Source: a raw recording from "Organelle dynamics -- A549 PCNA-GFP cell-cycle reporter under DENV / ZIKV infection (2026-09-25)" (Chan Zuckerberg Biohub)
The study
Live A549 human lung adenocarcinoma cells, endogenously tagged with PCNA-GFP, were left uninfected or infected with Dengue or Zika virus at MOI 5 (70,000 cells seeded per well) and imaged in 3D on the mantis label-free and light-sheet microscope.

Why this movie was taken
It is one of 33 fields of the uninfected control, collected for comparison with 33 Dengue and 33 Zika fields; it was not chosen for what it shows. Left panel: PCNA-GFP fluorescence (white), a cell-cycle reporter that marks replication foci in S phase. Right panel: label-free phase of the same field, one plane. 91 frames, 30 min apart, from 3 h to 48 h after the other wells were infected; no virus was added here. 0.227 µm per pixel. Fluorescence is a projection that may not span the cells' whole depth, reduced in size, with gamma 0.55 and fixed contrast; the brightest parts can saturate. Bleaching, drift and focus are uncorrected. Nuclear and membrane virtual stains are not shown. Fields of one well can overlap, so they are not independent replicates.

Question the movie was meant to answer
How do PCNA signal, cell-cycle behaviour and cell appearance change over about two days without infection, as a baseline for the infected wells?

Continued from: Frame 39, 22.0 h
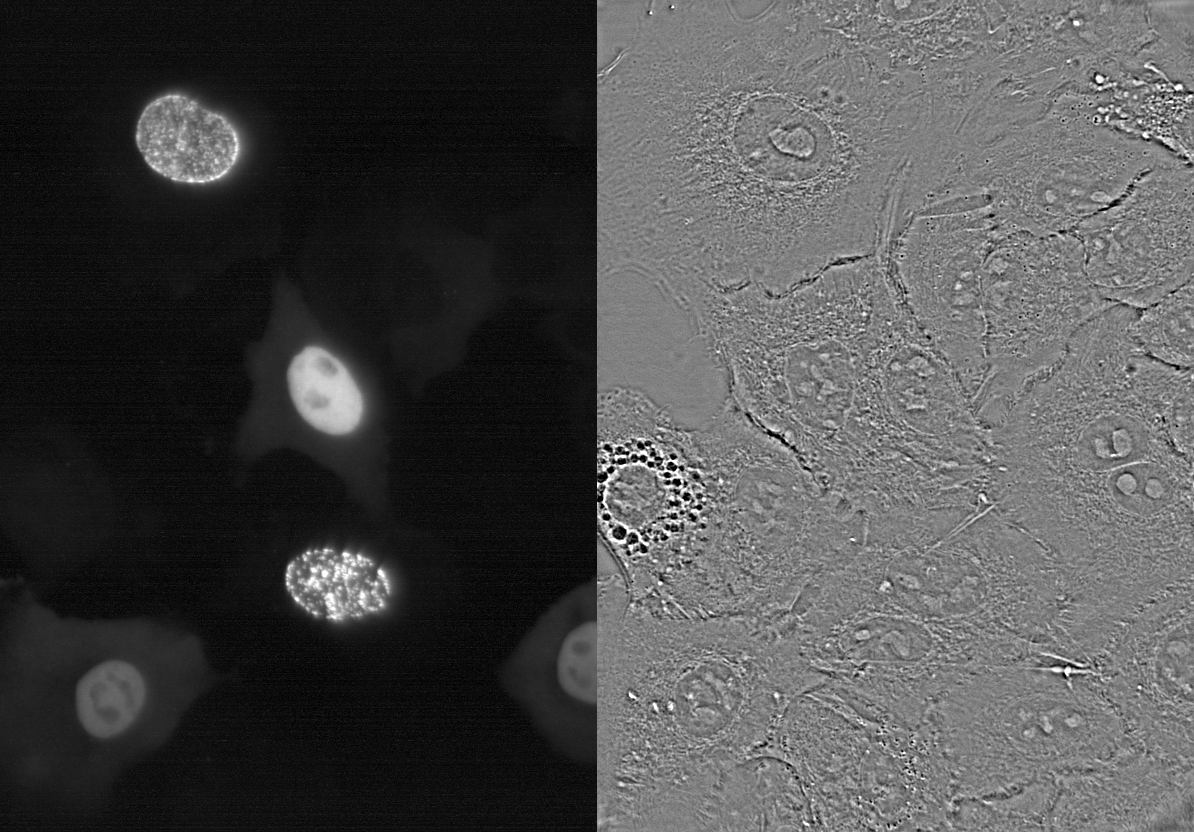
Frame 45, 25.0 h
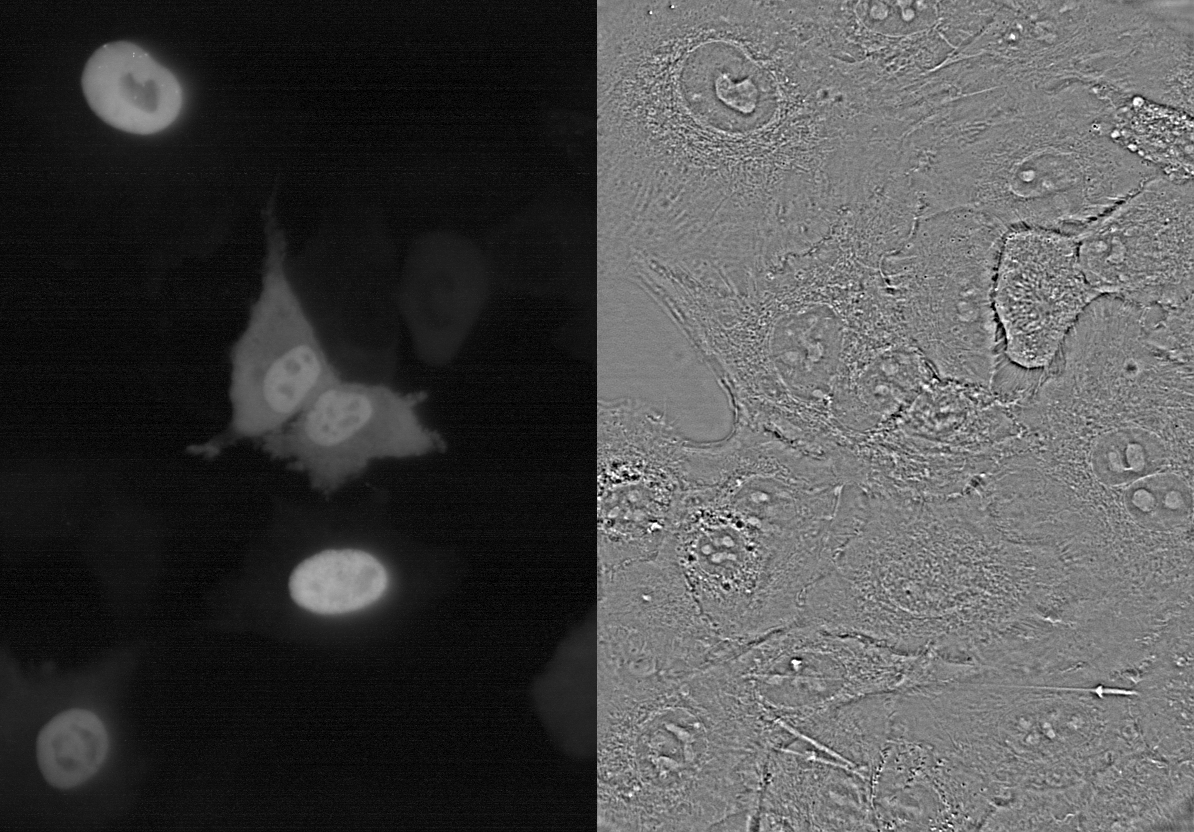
The central cell divides after only about 2 h in G2. Its nucleolar gaps fade and its nucleus dents at 22.5 h, suggesting prophase; by 23 h it has rounded and blebbed, with PCNA throughout, so the envelope has broken down. At 23.5 h two daughters are already rebuilding nuclei. They respread side by side, nucleoli reappearing as PCNA returns to the nuclei.

The lower neighbour finishes S around 23–23.5 h, after about 14.5 h. By 25 h its nucleoli blur, so it is probably nearing prophase. The upper cell passes from coarse foci at 23.5 h to nearly smooth PCNA at 24.5 h, ending S after about 12.5 h, so S length varies among cells.

The vacuolated cell contracts at 23 h and becomes two vesicle-filled cells with distinct nuclei by 25 h. This is strong evidence that it is viable and divided, sharing out its vesicles. A PCNA-poor cell at upper right contracts at 25 h, possibly entering mitosis. Of the large cell's daughters, one carries its nucleus out of the field by 24.5 h while its cytoplasm still reaches in; the other shows no foci about 7.5 h after cleavage.

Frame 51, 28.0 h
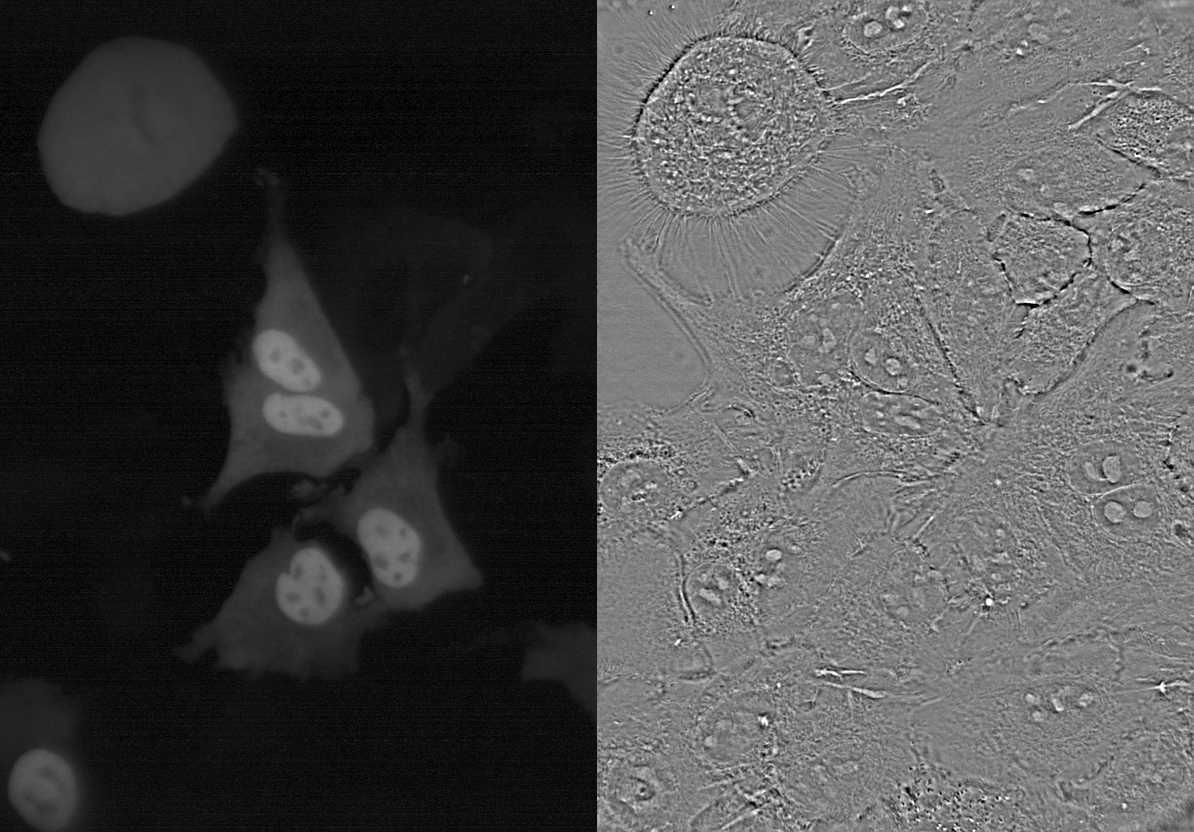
The lower neighbour divides, ending a G2 of about 2 h like the central cell's. By 25.5 h it has rounded and PCNA fills it evenly, so the envelope has broken down. By 26 h two daughters are blebbing and respreading with nuclei reforming. PCNA then concentrates in their nuclei around dark nucleoli, probably by import, and a gap opens between them as they crawl apart.

The upper cell enters mitosis more slowly, about 3.5 h after S. Its PCNA stays smooth and nuclear through 27.5 h, then by 28 h spreads through a contracting cell ringed by retraction fibres. The faint dark interior streak may be chromosomes or nucleolar remnant excluding PCNA.

The PCNA-poor cell at upper right did enter mitosis: it is two rounded bodies at 25.5 h, which re-flatten.

The central cell's daughters remain in G1. By 27.5 h their cytoplasm shows no clear border, so overlap or failed cytokinesis are both possible. The earlier daughter still in view shows no foci 10.5 h after cleavage.

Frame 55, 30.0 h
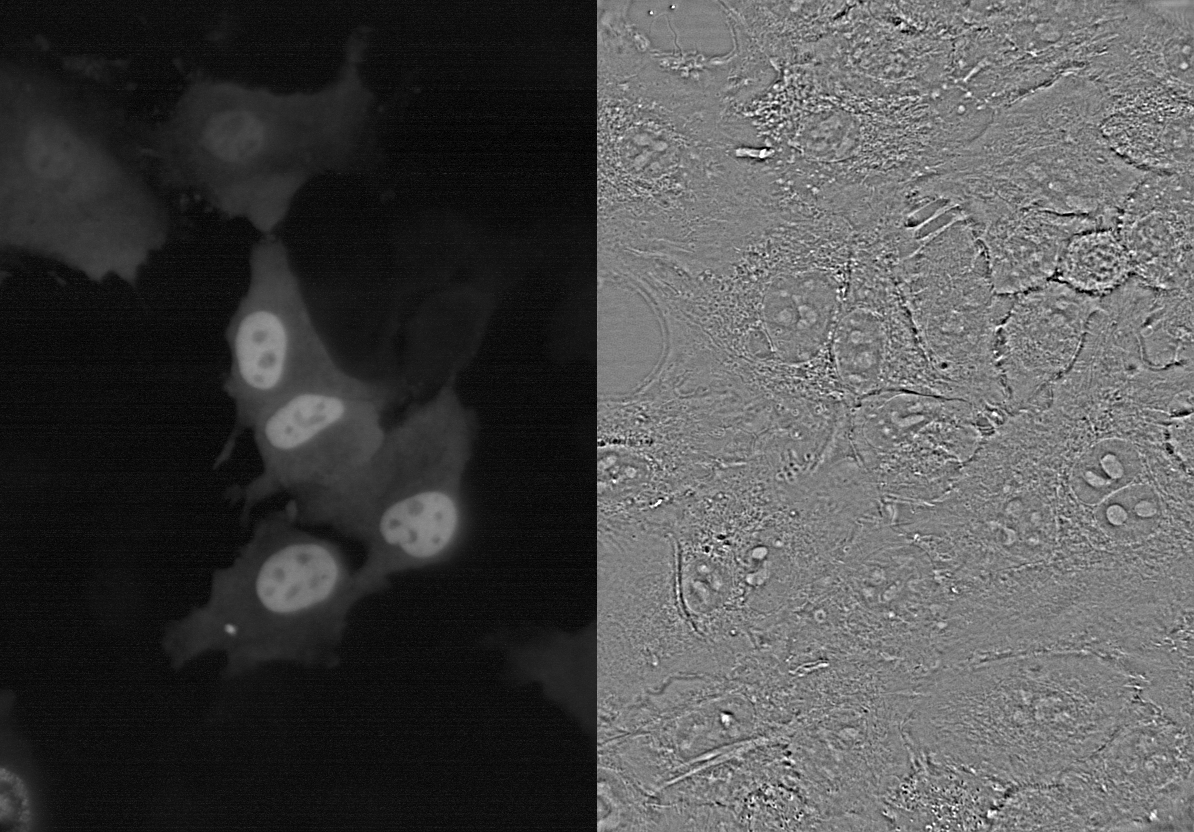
The upper cell completes mitosis, and its daughters begin G1. At 28.5 h it has elongated, with blebbing ends and a PCNA-excluding patch in each half, fitting separating chromosomes in anaphase or telophase; the dark streak at 28 h was therefore probably a metaphase plate. By 29 h two cells have respread, and by 30 h PCNA modestly exceeds the cytoplasmic level in each nucleus, probably by renewed import.

The large lower cell's daughter still in view enters S. Its PCNA is smooth at 28.5 h but forms distinct foci by 29 h, about 11.5 h after cleavage, giving this line its first observed G1 length.

The central cell's daughters keep smooth G1 nuclei that move apart, and a border between them emerges in phase, favouring overlapping separate cells over failed cytokinesis. The lower neighbour's daughters also remain in G1.

A PCNA-poor cell at upper right rounds at 29 h and is replaced by smaller blebbing bodies by 29.5 h, probably another division.

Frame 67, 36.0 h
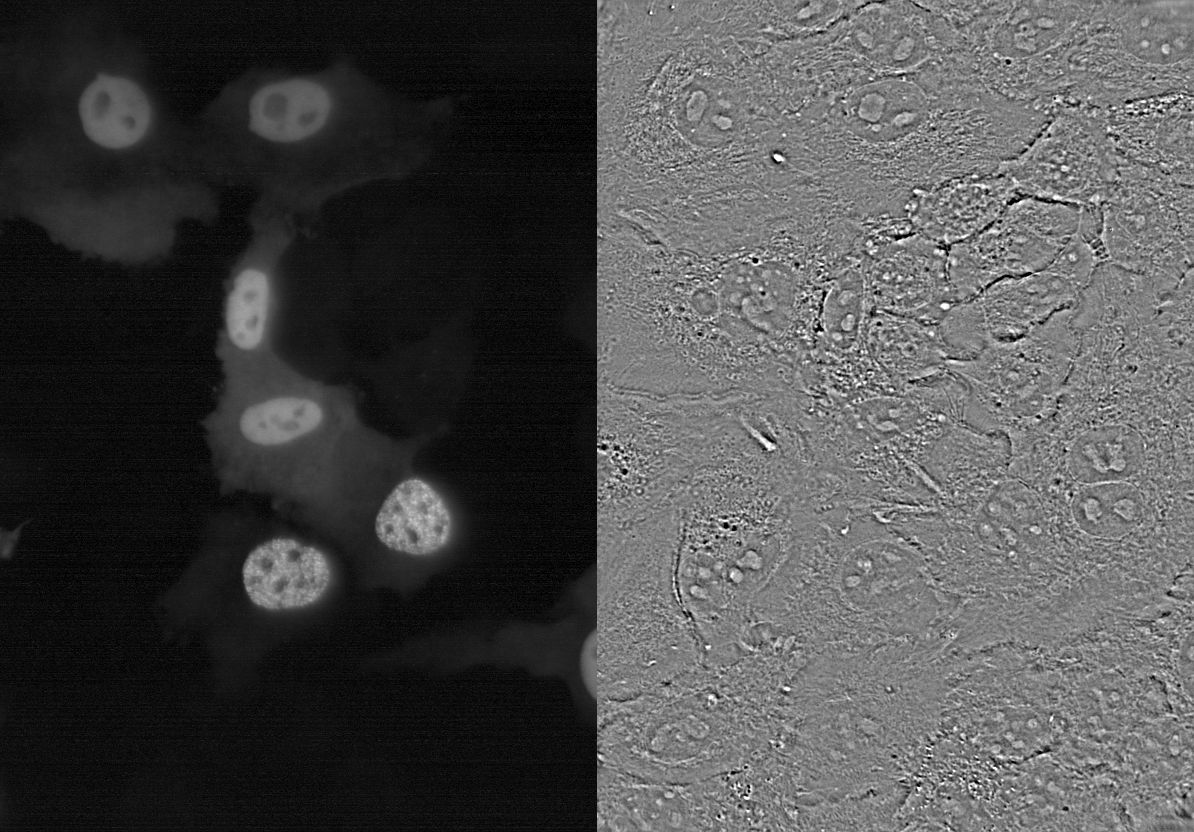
The lower neighbour's two daughters, followed without a break since their birth, enter S phase at different times. In the right-hand one, PCNA begins gathering into foci at 31 h; its sister stays smooth until 32 h, shows foci at 32.5 h and is packed with them by 33 h. Both patterns then spread into a finer grain, repeating the early-S sequence of their parent's generation. G1 therefore lasted only about 5 and 6.5 h. The central cell's daughters still show no foci some 12.5 h after division, so G1 seems to vary more than S. A cleft between this pair at 34 h further favours completed cytokinesis.

The upper cell's daughters remain in G1. PCNA concentrates in their enlarging nuclei around prominent nucleoli, probably by import plus synthesis. At the right edge, a tagged nucleus comes into view from 32 h inside cytoplasm that never left the field, so it is probably the large cell's other daughter. Its visible part is smooth at 36 h, 18.5 h after cleavage, whereas its sister began S at 11.5 h.

PCNA-poor cells keep dividing. One near the lower edge contracts at 30.5 h and is split by a new border at 31 h; two more round at 35 h, and each is two rounded bodies at 35.5 h that spread by 36 h. Spreading cells also cover the remaining gaps, so the layer approaches confluence while still dividing.

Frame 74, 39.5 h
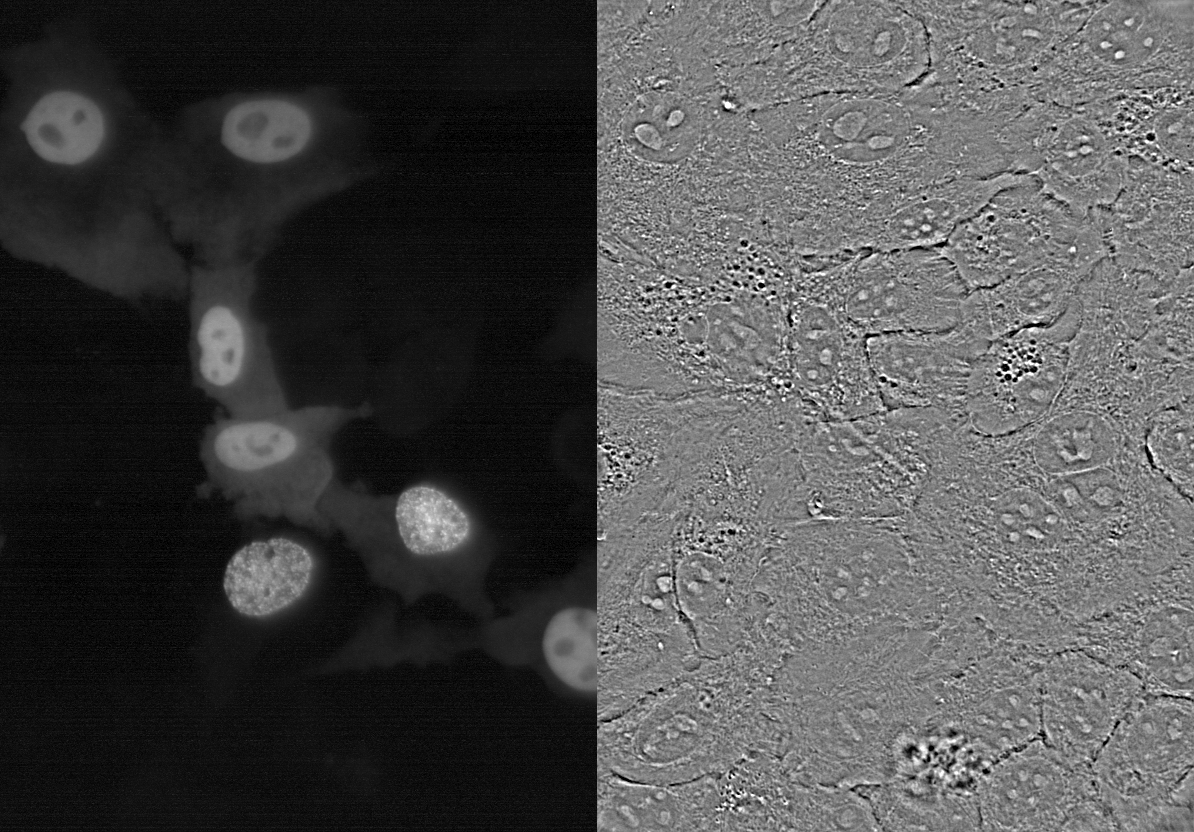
One untagged or PCNA-poor cell near the lower edge of the layer probably dies by apoptosis. A flat, vesicle-rich cell occupies that place at 35.5–36 h; by 36.5 h a compact, heavily blebbed body stands there instead and the vesicle field is gone, which favours death in place over a dead cell drifting in. The body breaks into an irregular cluster without re-flattening over the next 3 h, whereas the dividing cells here respread within about an hour. Dark vesicles or droplets also gather in several PCNA-poor cells that keep intact nuclei, so neither occasional death nor vacuolation alone indicates infection.

The lower pair continues S phase, about 8.5 and 7 h in. Their PCNA grain becomes finer and denser, partly masking the nucleoli, while the right-hand sister retains brighter points. Neither shows coarse late-S foci.

The central cell's daughters stay smooth about 16 h after cleavage, extending their G1. The upper cell's daughters remain in G1 at about 10.5 h; their spreading cytoplasm closes the gap between them by 39.5 h. The tagged cell at the right edge, probably the large cell's other daughter, moves farther into view with smooth PCNA about 22 h after that cleavage.

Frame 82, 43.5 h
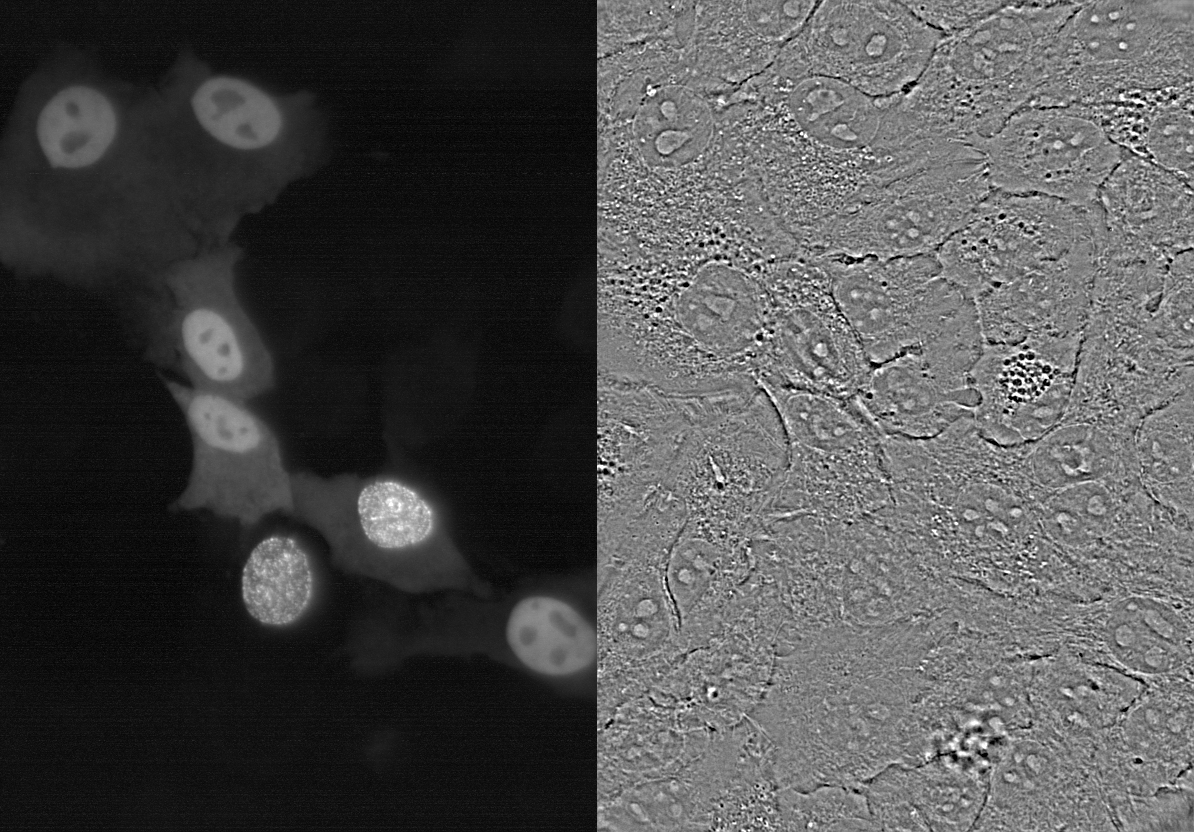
The lower sister pair moves through mid S phase, replication timing shifting toward heterochromatin. About 12.5 h in, the right-hand sister concentrates PCNA along its nuclear rim and in interior bright patches and lines that probably follow nucleolar borders. The left-hand sister, about 11 h in, develops a beaded rim by 43 h. This broadly matches their parent's generation, so S order and pace are similar despite the denser layer.

The central cell's daughters still lack foci about 20 h after cleavage. Prolonged G1 or quiescence is possible, perhaps favoured by crowding, although PCNA-poor neighbours still divide: one at lower left is rounded at 41 h, two blebbing bodies by 41.5 h and respread by 43 h, and another at the lower edge rounds at 41.5 h. The upper cell's daughters also stay smooth at about 14.5 h, and after 41.5 h nuclear PCNA begins to fall in the left-hand one. The right-hand tagged cell, smooth for some 7 h in view, has outlasted the G2 phases measured here, which favours G1, about 26 h long so far if it is the large cell's other daughter.

The presumed apoptotic body persists as loose fragments, by now lying over intact nuclei of neighbours, and never re-flattens, strengthening the case for death.

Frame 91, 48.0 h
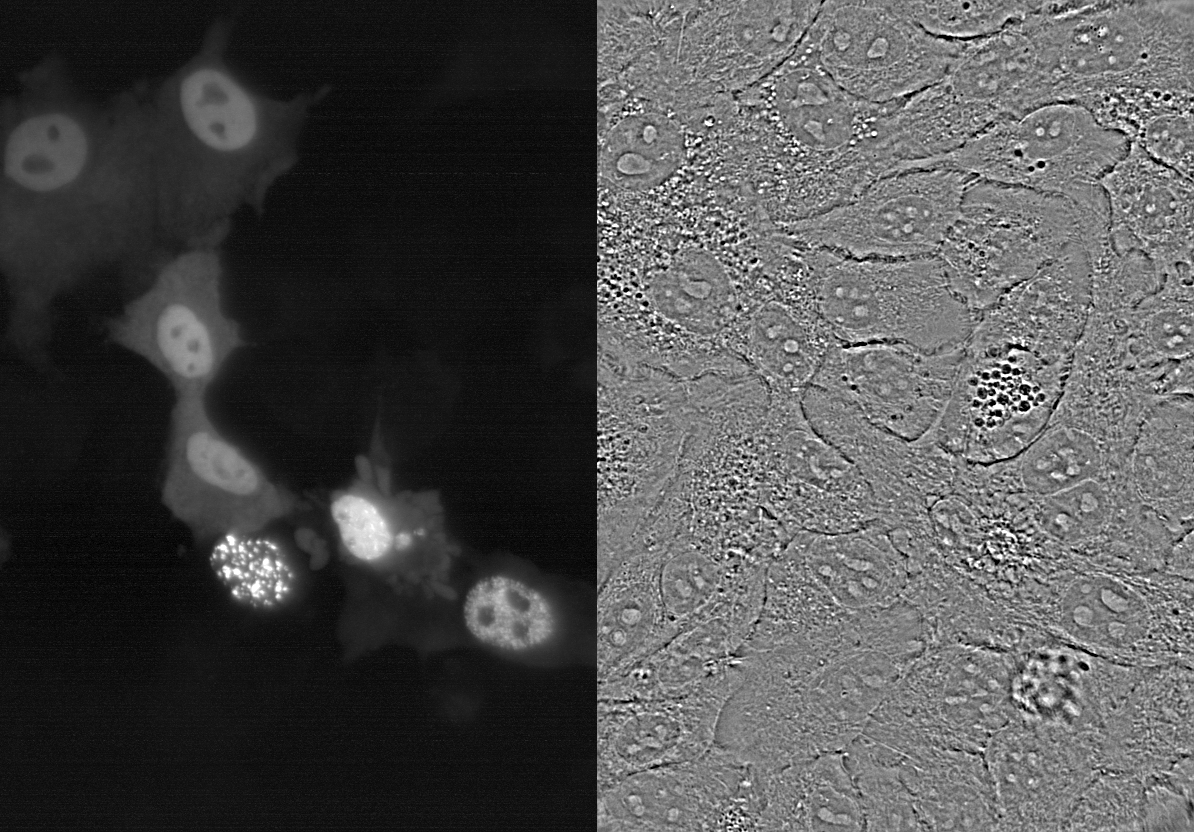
The right-hand sister probably begins to die from within S phase. At 47.5 h, about 16.5 h into S, it still holds coarse late-S foci in an intact nucleus. By 48 h the nucleus is smaller, bright and nearly uniform, and the cytoplasm has broken into blebs. PCNA stays concentrated in the nucleus instead of flooding the cell, which argues against mitosis and suits apoptosis with chromatin condensation. Replication stress or light damage could be the trigger, but the movie ends too soon to confirm death. With no virus added, this is background loss.

Its sister survives into late S, about 15.5 h in: PCNA's beaded rim and fine grain gather into large, isolated foci by 48 h.

The tagged cell on the right switches from smooth PCNA at 46 h to foci at 46.5 h, which then become finer, confirming G1 and showing that cells in the crowded layer can still start replication. If it is the large cell's other daughter, its G1 lasted about 29 h against 11.5 h in its sister. The central and upper cells' daughters remain smooth about 24.5 and 19.5 h after division. In the left-hand upper daughter, nuclear PCNA falls by about a quarter from 43.5 h while its sister's holds steady. Other human cells lose tagged PCNA as they leave the cycle [PMC5464964], so it may be becoming quiescent, though a focus change could contribute.

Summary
PCNA clamps load at replication forks in S phase, unload when copying ends, and disperse when the nuclear envelope breaks down, so the reporter follows each tagged cell through its cycle. Four tagged cells started out of step and all divided. The large lower cell, already in S at 3 h, finished by about 13.5 h and rounded at 17 h. The central, lower and upper cells entered S at about 4.5, 8.5 and 12 h, moved from fine foci to rim and then coarse foci, finished at about 21, 23 and 24.5 h, and divided at about 23, 25.5 and 28 h. Their daughters rebuilt nuclei, probably re-importing PCNA, and respread within about an hour. One daughter of the large cell began S at 29 h and the other, probably the tagged cell at the right edge, at 46.5 h; the lower pair began at 31 and 32.5 h, while two other pairs stayed smooth to 48 h. PCNA-poor cells divided throughout, including a vacuolated one that first looked unhealthy. Meanwhile the island closed into a nearly confluent layer with growing vesicle content. One unlabelled cell probably died from 36.5 h, and one tagged cell probably at 48 h.

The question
Partly answered. Uninfected cells cycle asynchronously: S lasts about 12.5–16.5 h, G2 2–3.5 h and rounding to cleavage about an hour or less, while G1 ranges from about 5 h to more than 24 h. Frames at 4.5, 13.5, 17–17.5, 21–23.5 and 28–29 h show these transitions, and 48 h shows crowding, vesicles and probable death. PCNA signal changes mainly by redistribution; uncorrected bleaching and focus, and saturation of the brightest foci, prevent a quantitative baseline for its level. Lineages of three dividing cells were followed frame by frame; one daughter's nucleus left the field and its identity rests on its cytoplasm staying in view. Two other fields of this uninfected well also fill in and keep dividing, and in one a tagged cell collapses from S at about 41 h and stays compact to 48 h. Few cells carry readable tag, so normal rates of division, arrest and death need all the fields. No infected field was compared, so viral effects cannot be judged.

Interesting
1. G1 length varies far more than S, even between sisters: about 5 and 6.5 h in one pair, probably 11.5 and 29 h in another, over 19 h in two more. In one late daughter nuclear PCNA also falls, as in other cells leaving the cycle [PMC5464964]. Inherited damage, p21 or crowding could set it. I am confident of the spread, less of the 29 h value and of quiescence. Test with wider fields that keep both sisters, a CDK2 sensor and p21 staining at several densities.

2. A tagged cell about 16.5 h into S collapsed between 47.5 and 48 h while its sister continued, and the similar collapse in another uninfected field ended in a compact body that never respread. This could mean replication stress, phototoxicity or chance. Apoptosis is likely but unconfirmed. Test with a caspase-3 reporter, γH2AX staining and reduced light dose.

3. A binucleate-looking, PCNA-poor cell apparently left three nuclei at 15.5 h, whereas another pair of closely pressed nuclei persists undivided from 3 to 48 h. Extra centrosomes could drive multipolar division, and tetraploid arrest could hold the other. Confidence is low because phase hides borders and ploidy. Test with DNA, centrin and membrane labels, imaging in 3D.

